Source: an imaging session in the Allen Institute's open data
# A sideways glance drives the upper layers of one mouse's visual cortex as hard as a new picture

In this mouse, a new picture was not the only strong event for the excitatory cells of primary visual cortex. They answered a change of picture, as expected, and grew quiet while the animal drank its reward. Then, about five seconds later and with the same picture still flashing, they fired at least as hard as they had at the change.

The likely cause was a habit. As the mouse finished drinking it flicked its eye sideways, which put the old picture on a different part of the retina and woke cells that had been ignoring it. The animal also often overlooked one picture that these cells signalled clearly. The cells seemed to describe the retinal image and its recent history, and the size of their response was a poor guide to the mouse's mistakes.

## The circuit and the experiment

Primary visual cortex (V1) receives signals from the retina through the thalamus. Its layer 2/3 excitatory cells combine input from layer 4 and from their neighbours, under strong local inhibition, and pass the result to higher visual areas. Each looks at a small patch of the scene, its receptive field, which moves whenever the eye moves.

The Allen Institute imaged 120 of these cells, 175 µm deep, in a six-month-old female mouse. The cells made GCaMP6f, a protein that brightens with the calcium that enters during firing. The head-fixed mouse stood on a running disc and watched a natural picture flash for 250 ms every 750 ms. It earned water by licking when the picture changed, and occasionally a flash was omitted. It had trained on other pictures and had seen these eight in only one earlier session. Five minutes of grey screen came before and after the hour-long task, and a short film ended the session.

The mouse was eager. It ran for 79% of the task and caught 134 of 153 changes, with a median reaction time of 0.53 s. Five more changes were rewarded automatically. It also licked early very often, which postponed the next change, so a picture typically flashed 26 times in a row.

Below, the "population response" is the summed size of the cells' calcium events after a flash. A value of 1 is the response to the same picture when much repeated, from its thirteenth flash onward. Ranges in brackets are 95% confidence intervals.

## A few cells carry each picture

Activity rose about 65 ms after a picture appeared and peaked near 130 ms. An average flash produced a detectable event in only 1.6 of the 120 cells, and a third of flashes produced none. The median cell had about one event every two minutes. A typical event raised fluorescence by 37%, one in a hundred exceeded 160%, and large ones fell by half in about 0.2 s. Isolated spikes probably escaped detection, so these rates are lower limits.

Even so, 82 cells distinguished the pictures better than chance, and they were narrowly tuned. Their median sparseness was 0.87, where 0 means equal responses to all eight and 1 means a response to just one. The population's fluorescence identified the picture on 77% of held-out single flashes, against 12.5% by chance.

Twelve cells supplied 52% of all task activity. Those same twelve supplied only 4% during the film, and none was among the film's twelve most active. The quiet majority therefore seems to be waiting for the right stimulus. A high firing threshold and strong inhibition would produce this arrangement, though neither was measured.

## A new picture excites the cells, and drinking quiets them

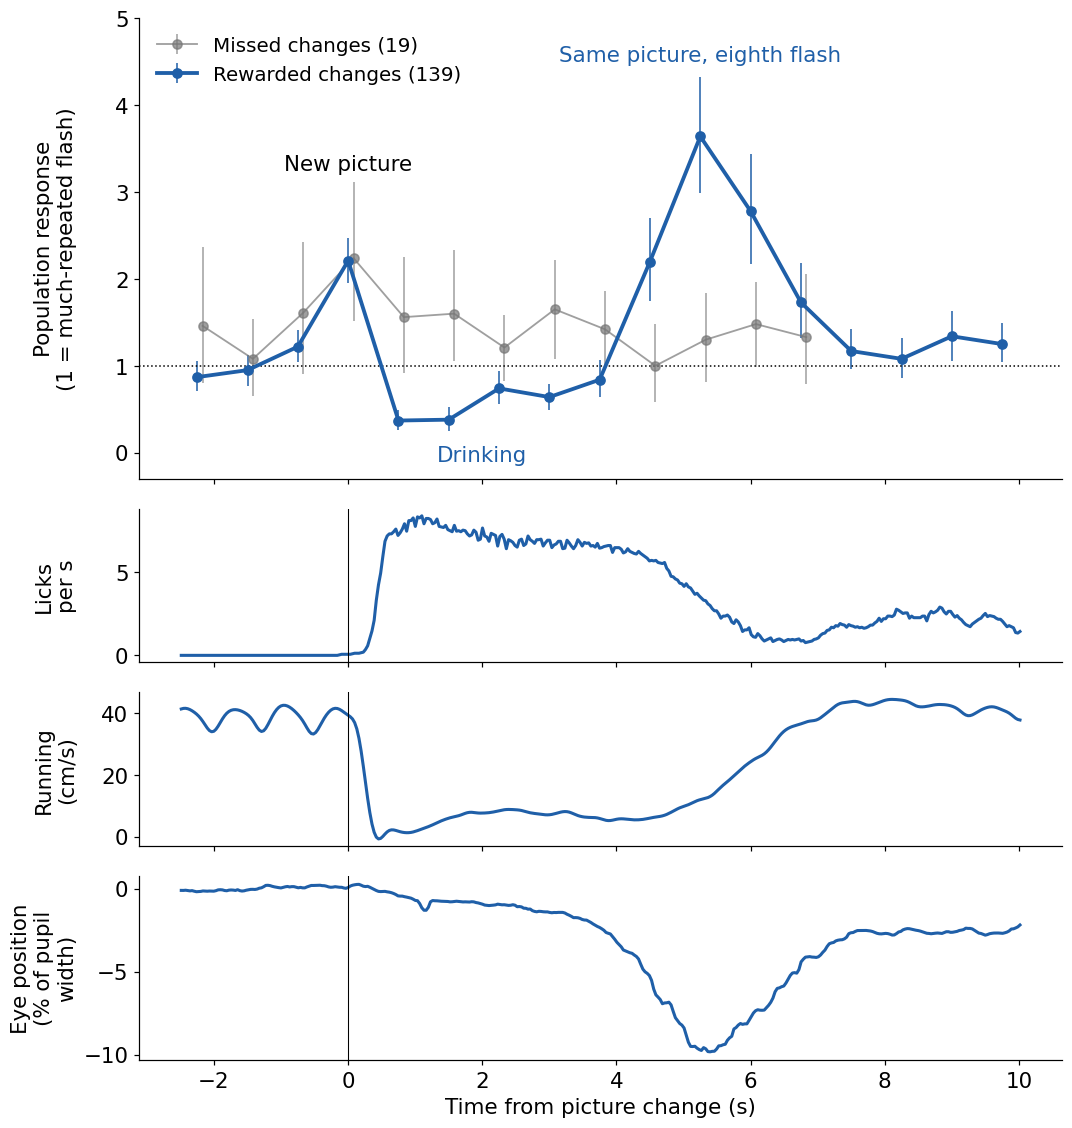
A new picture evoked a population response of 2.2 (2.0 to 2.5). Thirteen cells were individually stronger on the change, and five supplied half of the extra activity. The most extreme fired on 18 of 19 first appearances of its picture and on only 4% of repeats. This is the standard signature of adaptation, in which recently used inputs weaken and fresh ones do not. A model with depressing synapses reproduces it in this task (Hu and colleagues, PLoS Computational Biology, 2021).

On the next two flashes the response fell to 0.37 (0.27 to 0.49). Simple adaptation cannot explain that, because the cells were weaker on the second flash than on the twentieth. The dip went with drinking. After the 19 missed changes, the same two flashes gave 1.6. Most misses involved a single picture, but the contrast held for that picture alone, at 0.14 with water and 1.4 without.

The mouse stopped running to drink, and running is known to raise visual responses in V1. Here it made little difference. With the eye steady, much-repeated flashes gave 0.9 when the mouse was still and 0.8 at full speed. Abrupt stops that earned no water produced no dip, and neither did dry licking on the run. But dry licking at a standstill, seen mostly at the very end of the task, lowered the response to 0.5.

Standing and licking thus seems to bring a state of low visual gain, for which the water itself may not be needed. The pupil narrowed by 4% during a drink, so a fall in arousal signals such as acetylcholine or noradrenaline is a reasonable guess.

## The end of a drink brings a second surge

On the eighth flash of a rewarded picture, 5.25 s after the change, the population response reached 3.6 (3.1 to 4.3). In overall fluorescence, which also includes weak activity and the surrounding axons and dendrites, the surge and the change response were equal, both about 1.9 times the usual level.

The cells were not counting flashes. After short, medium and long drinks, ending at about 4.6, 5.2 and 6.0 s, the surge peaked on the seventh, eighth and ninth flash. Missed changes brought no surge.

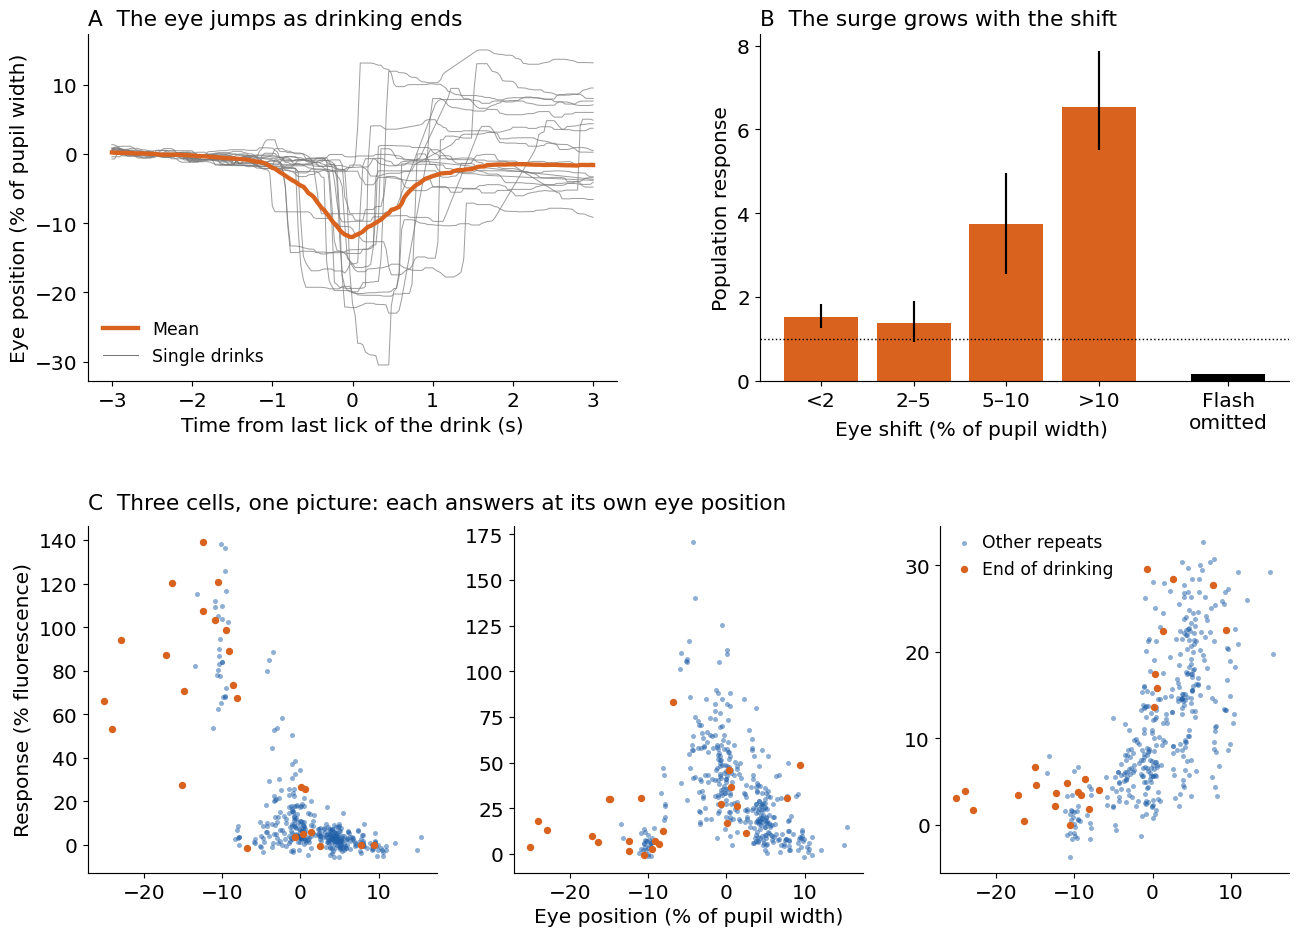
The eye could be tracked for about the first three quarters of the task. In 88 of 111 drinks it swung sideways, in one consistent direction, about half a second before the last lick. Only 16% of randomly chosen moments held such a movement. The eye travelled about 17% of the pupil's width and stayed away for a little over a second, long enough to catch one or two flashes.

The surge grew with the displacement. Flashes at the end of drinking gave 1.5 when the eye had stayed put and 6.5 (5.5 to 7.9) when it had moved by more than a tenth of the pupil's width. The surge also needed a picture. On the 15 occasions when a flash was omitted at this moment, the response was only 0.15.

The mouse resumed running at about the same time, but that was not sufficient. Running starts elsewhere in the task gave about 1 with a steady eye and 1.9 with an eye shift. Sideways movement of the brain under the microscope did not predict the size of the surge.

The surge was not a replay of the change response. A change amplified a picture's regular responders and its rare responders about equally, by 2.3 and 2.5 times. The surge amplified the regulars by 2.1 times and the rare responders by 6.4. In all, 49 cells were significantly more active in the surge, compared with 13 at the change. The cell that most reliably marked a change fired on only 1 of 35 end-of-drink flashes of its picture.

The eye movement probably slides different parts of the picture into the receptive fields, although these were not mapped. Two things then seem to raise the response. One is freshness, as expected if the newly driven inputs have not adapted. When the eye jumped opposite to its habitual direction and stayed there, the first flash gave 1.9 and the second was back to about 1.

The other is the eye's position itself. After jumps in the habitual direction, the first flash gave 5.0 and the second still gave 4.1. In one 80-second stretch the eye lingered on that side, with the pupil unusually wide, and repeated flashes of three pictures kept giving 2.6, against 0.8 at the usual position. Escape from a few seconds of adaptation therefore explains only part of the surge.

A signal about the movement itself may also contribute. A modest surge remained without an eye shift, but eye jumps in front of the grey screen before the task raised the very low activity there severalfold. Later in a picture's run, shifts in the opposite direction gave 1.6 against 3.4 for the habitual one, though they also left the eye in a different place. Other work shows that V1 receives a non-visual, direction-specific signal from the pulvinar nucleus of the thalamus during rapid eye movements (Miura and Scanziani, Nature, 2022). Visual cortical cells that are excited by such movements also tend to favour one direction (King and colleagues, eNeuro, 2023).

## Cells keep their picture, but gaze sets how strongly many answer

The lower row of the figure above shows three cells that preferred the same picture. One fired with the eye to one side, one near the centre and one to the other side. A shift of a tenth of the pupil's width could take a cell from near silence to its full response. A general change in arousal would not be expected to sort cells in this way.

Horizontal eye position affected the response in 59 of the 82 selective cells, after allowing for running, pupil size, elapsed time and repetition. It still did so in 41 when drinking and the surge were left out. Among the 20 strongest cells, eye position predicted a median of 21% of the flash-to-flash variation on held-out trials, and up to 55%. Without drinking and the surge the median fell to almost nothing, although about a third of these cells stayed above 10%. Running and pupil size together predicted essentially nothing in the typical cell. In some cells, then, part of what looks like unreliable firing is probably a reliable response to a slightly different retinal image.

Which picture a cell preferred was fairly stable. Sixty of the 82 cells had the same favourite in both half-hours, compared with 66 when the two samples were interleaved in time. Among the 20 strongest, 19 kept their favourite. Response size changed more, by over twofold between half-hours in 43 cells, against 26 for interleaved samples. Of the 43, 33 grew stronger. Slow drift of gaze predicted these changes only weakly (correlation 0.24). The pupil also widened by about 30% and the imaged field crept sideways, so the cause remains open.

Of the 59 gaze-sensitive cells, 47 responded more as the eye moved toward the seldom-used, post-drink position, counting the surge itself. One guess is that hundreds of repetitions had lastingly weakened responses to each picture at its customary place on the retina. Familiar pictures are known to evoke less activity in these cells (Garrett and colleagues, eLife, 2020), and early familiarity might be specific to the viewpoint. A duller possibility is that the shifted gaze simply brought a more effective part of the display into view.

## A separate group fires when the picture disappears

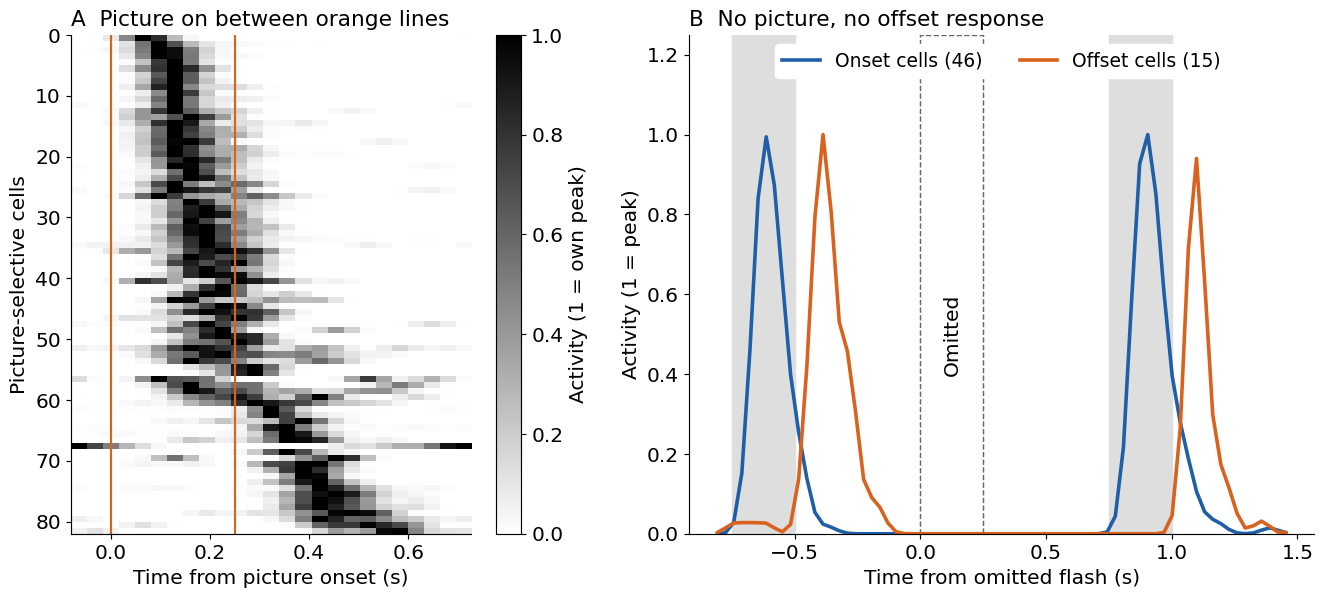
The selective cells divided by timing. Forty-six placed more than 80% of their activity during the flash, centred about 160 ms after it began. Fifteen placed more than 80% after it, centred about 170 ms after it ended. The other 21 were mixed. A cell's balance between the two periods was highly repeatable across separate trials (correlation 0.93).

The offset cells supplied a quarter of all flash-evoked activity and were as selective as the onset cells, with a sparseness of 0.88 in both groups. The identity of a picture thus passed through this layer twice, carried largely by different cells.

Firing in the gap could have meant anticipation of the next flash, but omissions argue against it. When their preferred picture was omitted, neither group produced a detectable event. Across all cells, activity during omissions was a tenth of that after flashes. These cells showed no sign of reporting a violated expectation.

Offset cells probably respond to the return to grey, which reverses the local change in brightness made by the picture's arrival. Rebound from inhibition is another possibility. Because every flash had the same length, a long fixed delay cannot be excluded. Offset cells were less enhanced by a change than onset cells, 1.4 against 2.8 times, but their turn came when the mouse was already braking for its reward.

## The size of the response does not dictate the choice

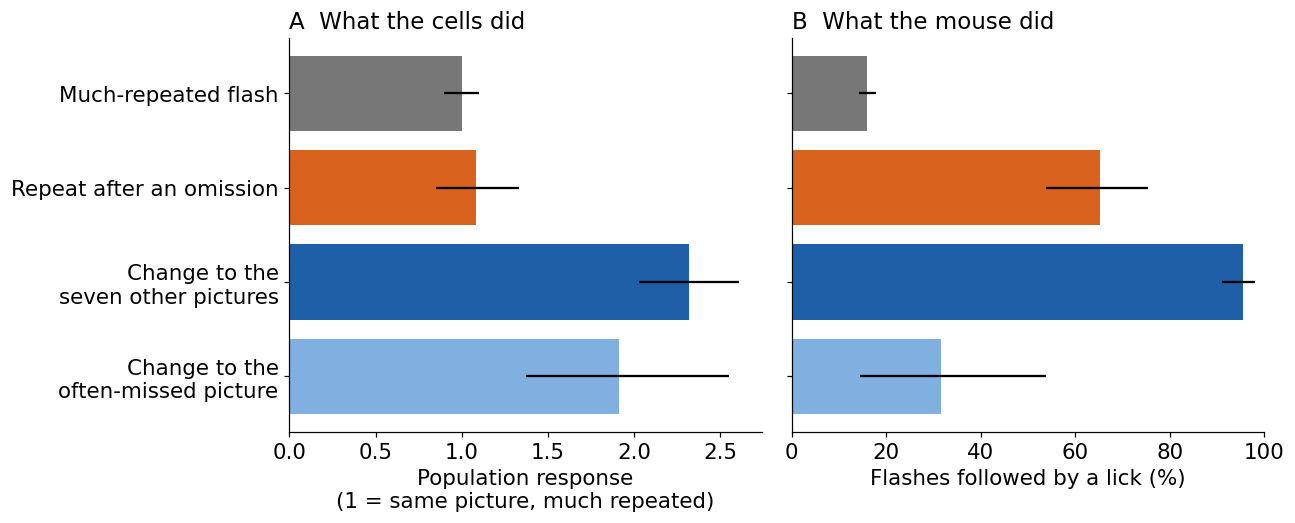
If adaptation makes new pictures evoke more activity, the animal could solve the task by licking whenever activity is high. Three observations limit that idea for this patch of cortex.

First, the mouse overlooked one picture in particular. It caught only 6 of 19 changes to that picture, against 128 of 134 changes to the other seven. Yet this picture evoked the second-largest summed change response of the eight, about half of it from one cell. The population identified it correctly on 11 of the 13 misses. Across all pictures, caught and missed changes evoked the same response, 2.2 in each case.

Second, the mouse often treated the flash after an omission as a change, although it never was one. Late in a picture's run it licked at 65% of 72 such flashes, against 16% of ordinary repeats. The population response was only 1.1 (0.85 to 1.3). Onset cells did recover somewhat during the longer gap, to 1.4, and overall fluorescence rose to 1.5. Depressing synapses predict both this recovery and the mistaken licks (Hu and colleagues, 2021), so the direction fits. But the flash that fooled the mouse drove these cells less than the picture it overlooked.

Third, ordinary repeats that happened to evoke at least as much activity as an average change drew no extra licks. The mouse licked after 15% of 184 such flashes, against 16% of the rest. Whether it mistook the post-drink surge for a change cannot be told. By the time licking had clearly stopped, the eye had usually returned and the surge had largely passed.

The decision probably rests on a much wider population, on other parts of the picture, or on a later stage that weighs more than total activity. These 120 cells cannot tell those options apart.

## The same grey screen, two levels of activity

Before the task, the mouse ran for 84% of the grey period and the cells were almost silent, with no event at all in 72 of them. After the task it sat still before the same grey screen, and activity was nearly nine times higher. Only 29 cells stayed silent, and total activity about equalled its average during the task.

Imaging noise was similar in the two periods. The rise began before the task ended, and it came in two stages. Activity in the gaps between flashes roughly tripled from the first half-hour to the last minutes of running. It tripled again when the mouse stopped running for the last 100 s, still licking often, and its pupil narrowed by 15%. That step points to a change of brain state on top of a slow drift. Stillness alone was not enough, because brief pauses before the task reached only a sixth of the later level. Nor is simple drowsiness a good fit, since the pupil was 13% wider after the task than before it.

One guess is that the state accompanying long bouts of running holds down spontaneous firing, so that the few picture-driven events stand out, and that sustained stillness releases it. The session contained only one long rest, however, and elapsed time, satiety and fatigue came with it.

## What this session adds

Sparse coding, adaptation and the absence of omission responses confirm what is known about these cells. The particular lesson of this mouse is how much its own routine shaped them. Within six seconds, the response to one unchanging picture varied about tenfold in detected events, and about fourfold in fluorescence, as the animal drank and then glanced aside. The habit may belong to this animal alone, and the evidence is correlational. The underlying constraint is probably general, since both a cell's tuning and any memory held in its adapted inputs are tied to a place on the retina.

